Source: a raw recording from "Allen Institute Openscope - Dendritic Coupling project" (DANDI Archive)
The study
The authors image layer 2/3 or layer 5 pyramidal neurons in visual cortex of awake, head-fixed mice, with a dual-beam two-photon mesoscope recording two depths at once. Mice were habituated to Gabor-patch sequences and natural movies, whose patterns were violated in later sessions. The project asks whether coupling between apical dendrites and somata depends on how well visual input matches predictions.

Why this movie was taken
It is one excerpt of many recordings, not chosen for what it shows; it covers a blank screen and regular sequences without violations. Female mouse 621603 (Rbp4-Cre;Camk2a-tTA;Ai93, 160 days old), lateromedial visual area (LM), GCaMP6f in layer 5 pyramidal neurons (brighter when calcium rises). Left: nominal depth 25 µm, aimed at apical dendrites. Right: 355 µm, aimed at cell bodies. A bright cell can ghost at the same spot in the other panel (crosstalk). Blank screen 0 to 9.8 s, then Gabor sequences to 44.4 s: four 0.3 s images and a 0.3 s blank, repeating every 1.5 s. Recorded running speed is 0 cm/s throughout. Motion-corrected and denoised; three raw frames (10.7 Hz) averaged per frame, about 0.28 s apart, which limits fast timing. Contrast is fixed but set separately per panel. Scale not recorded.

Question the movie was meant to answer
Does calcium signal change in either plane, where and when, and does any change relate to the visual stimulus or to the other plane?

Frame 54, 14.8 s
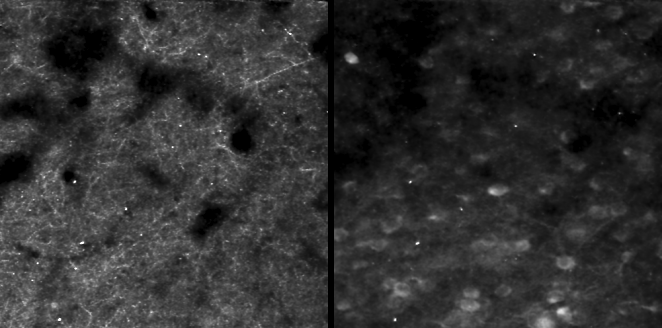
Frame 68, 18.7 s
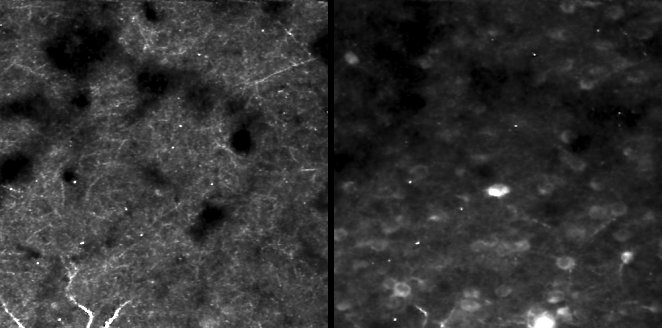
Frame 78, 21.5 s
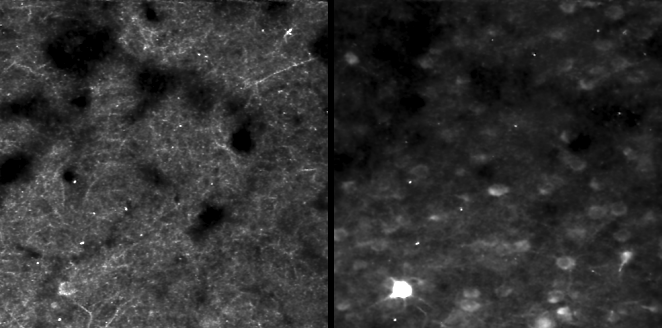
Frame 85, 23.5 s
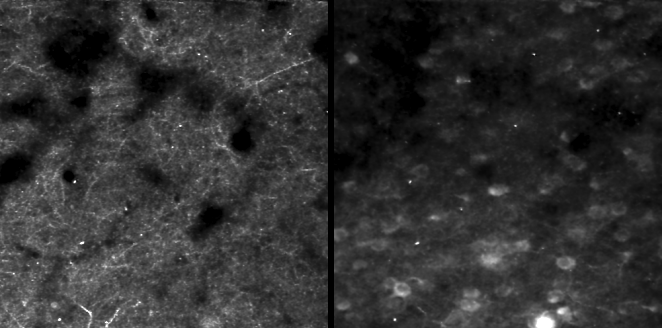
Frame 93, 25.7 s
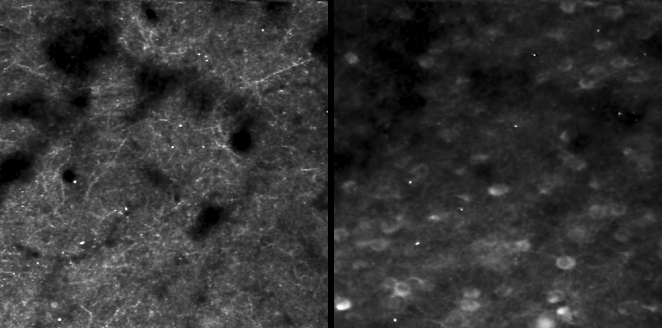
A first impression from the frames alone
A beaded deep process follows the lower-edge cell, not the mid-field soma it points toward. Seen: the same line of beads lights at 13.7 s (with the lower-edge cell's flare at 14.0 s), remains faint around 16.5 to 17.6 s, and is clear again at 18.7 and 22.6 s, each time with the lower-edge cell. It stays dark when the mid-field soma is saturated alone (1.1, 29.0, 38.8 to 39.1 and 42.7 to 43.0 s). This corrects the earlier suggestion that it belongs to the mid-field soma. Inference: it is probably an axon collateral or dendrite of the lower-edge neuron. At 14.0 s it was active while the candidate tuft branches were dark, so one neuron's deep process and tuft may be seen to dissociate.

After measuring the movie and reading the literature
Fine deep fibres and surface branches part company
In one mouse's visual cortex, thin beaded fibres lit with a cell at the frame edge rather than the neighbour they point at, and in 2 of their 4 clear flashes the surface branches that otherwise flash with that cell stayed dark or nearly dark; whether all three belong to one cell is not shown.

Layer 5 pyramidal neurons have a deep cell body and a tuft of dendrites near the surface. The question was which cell a line of deep beads follows, and whether it shows one neuron's deep and superficial parts acting separately.

What could not be tested comes first. Nothing traces the beads or the superficial branches to any soma, so common identity is inferred from timing. Only eight soma events in two 44 s clips of one mouse were scored.

The observation holds. Two beaded segments, arms of a V, brighten together at frames 50-51, 67-68 and 82-83 (z 5-13), each time with the lower-edge cell, and at none of five mid-field soma events without it. They are not crosstalk. In one clip alone the match is only p=0.06-0.12 after searching all somata. At the first flash, four of four tuft segments were dark (z 0-1, against 19-52 later).

Another recording proved to be the same field eight days later. There, edge cell and beads fired at frames 18-19 with tuft at only z2.7; at 25-26 edge cell and tuft fired (z37.5) with arm A dark and arm B marginal; at 45-46 the soma fired without tuft and with at most weak beads. Jointly, beads and edge cell correlate at r=0.60, beads and mid-field soma at 0.05.

I infer, at about 50%, that beads and tuft belong to the edge cell, so that in 2 of 4 bead flashes a somatic event failed, or nearly failed, to reach the tuft. That is well described: about 40% of somatic events in V1 layer 5 (PMC6974354). What is left as new is an example in LM.

Several measurements go against the one-cell reading. The later tuft event left arm A at 0.8 raw units against about 19 predicted, which an axon should not do (PMC6664352). Arm A had a small blip at frame 11 without the soma, and tuft and soma began one frame before the beads at frame 81. In the later clip A ramped before the soma event, the arc region rose twice without the soma, and a small tuft rise at 97-98 lacked a soma rise. The soma image is similar between events (0.78-0.99) except at later 45-46 (0.47-0.73).

Averaging three frames blurs order within 0.28 s but would not create or remove signals of this size. Denoising and focus could weaken a signal; short excerpts limit the counts; each panel is a single plane, so unseen parts of either structure may have been active. Full undenoised sessions would decide whether beads ever fire without this soma.

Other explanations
Exclusive shares, all judgements.

1. Beads belong to a second neuron, often co-active; tuft to the edge cell: about 25%. For: tuft without arm A at later 25-26; A-only blip at main frame 11; tuft and soma begin at main frame 81, one frame before the beads; beads decay fast while the soma decays slowly. Against: 4 of 4 two-arm flashes fall on edge-soma events.

2. Tuft belongs to another neuron off the lower edge; beads to the edge cell: about 12%. For: branches run off the frame, about 100 px sideways from the soma; a small tuft rise at later frames 97-98 has no matching edge-soma rise; tuft rises also correlate weakly with the mid soma (joint p=0.019) and a comma-shaped cell (r 0.38, p=0.013). Against: 3 of 3 large tuft events coincide with the edge soma, and a small tuft rise (z5 in 2 of 4 segments) accompanies the soma event at 62.

3. Neither beads nor tuft is the edge cell's: about 8%.

4. Beads belong to the mid-field soma: below 2%; 0 of 5 isolated events.

5. Artefact: about 4%. Crosstalk is excluded by the absent superficial counterpart, while the tuft's own ghost shows the check works. Clipping cannot hide beads or tuft. Focus shift or denoising could weaken a signal; recorded running was 0 at all scored events, but axial motion was not measured.

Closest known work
PMC6974354 (opened), nearest: Francioni et al. 2019, semi-simultaneous soma, trunk and tuft imaging in mouse V1 layer 5. About 40% of somatic events attenuate before the distal tuft; only 1.4% of tuft events lack a somatic event. Same: soma event without tuft event. Differs: sparse, reconstructed neurons in V1; no simultaneous fine deep processes. Left as new here: one example in LM, and the unproven reverse pattern in the deep processes.

PMC10860604 (opened): same consortium; planes not matched by neuron.

PMC5504123 (opened): basal-dendrite calcium in layer 5 depends on spike pattern and, in one cell type, distance; rat slices, no tuft comparison.

PMC6664352 (opened): review; action potentials reliably evoke bouton calcium, with more than 10-fold variation between boutons; no matched soma and tuft.

PMC13612898 (opened): layer 5 tuft spikes with synaptic inputs; most back-propagating spikes not detected as tuft spikes; no deep processes.

Beaulieu-Laroche 2019: known only through citations, not opened.

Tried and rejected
- Correlation map seeded on the clipped edge soma: noisy; replaced by a rise map seeded on the beads.
- NMF of the edge cell: components shaped by clipping; does not decide one cell or two.
- Generic search for thin processes matched to distant somata in all movies: few pass, mostly single-peak coincidences; not specific.
- Linked faint signal at 16.5-17.6 s: a plateau, not event-locked.
- Fragment C is not fully specific: z3 at main 112, z3.4 at later 74-75 without the edge soma.
- Not run: stimulus locking (too few events); axial-motion estimate; full-session correlation (only 160-frame clips available).

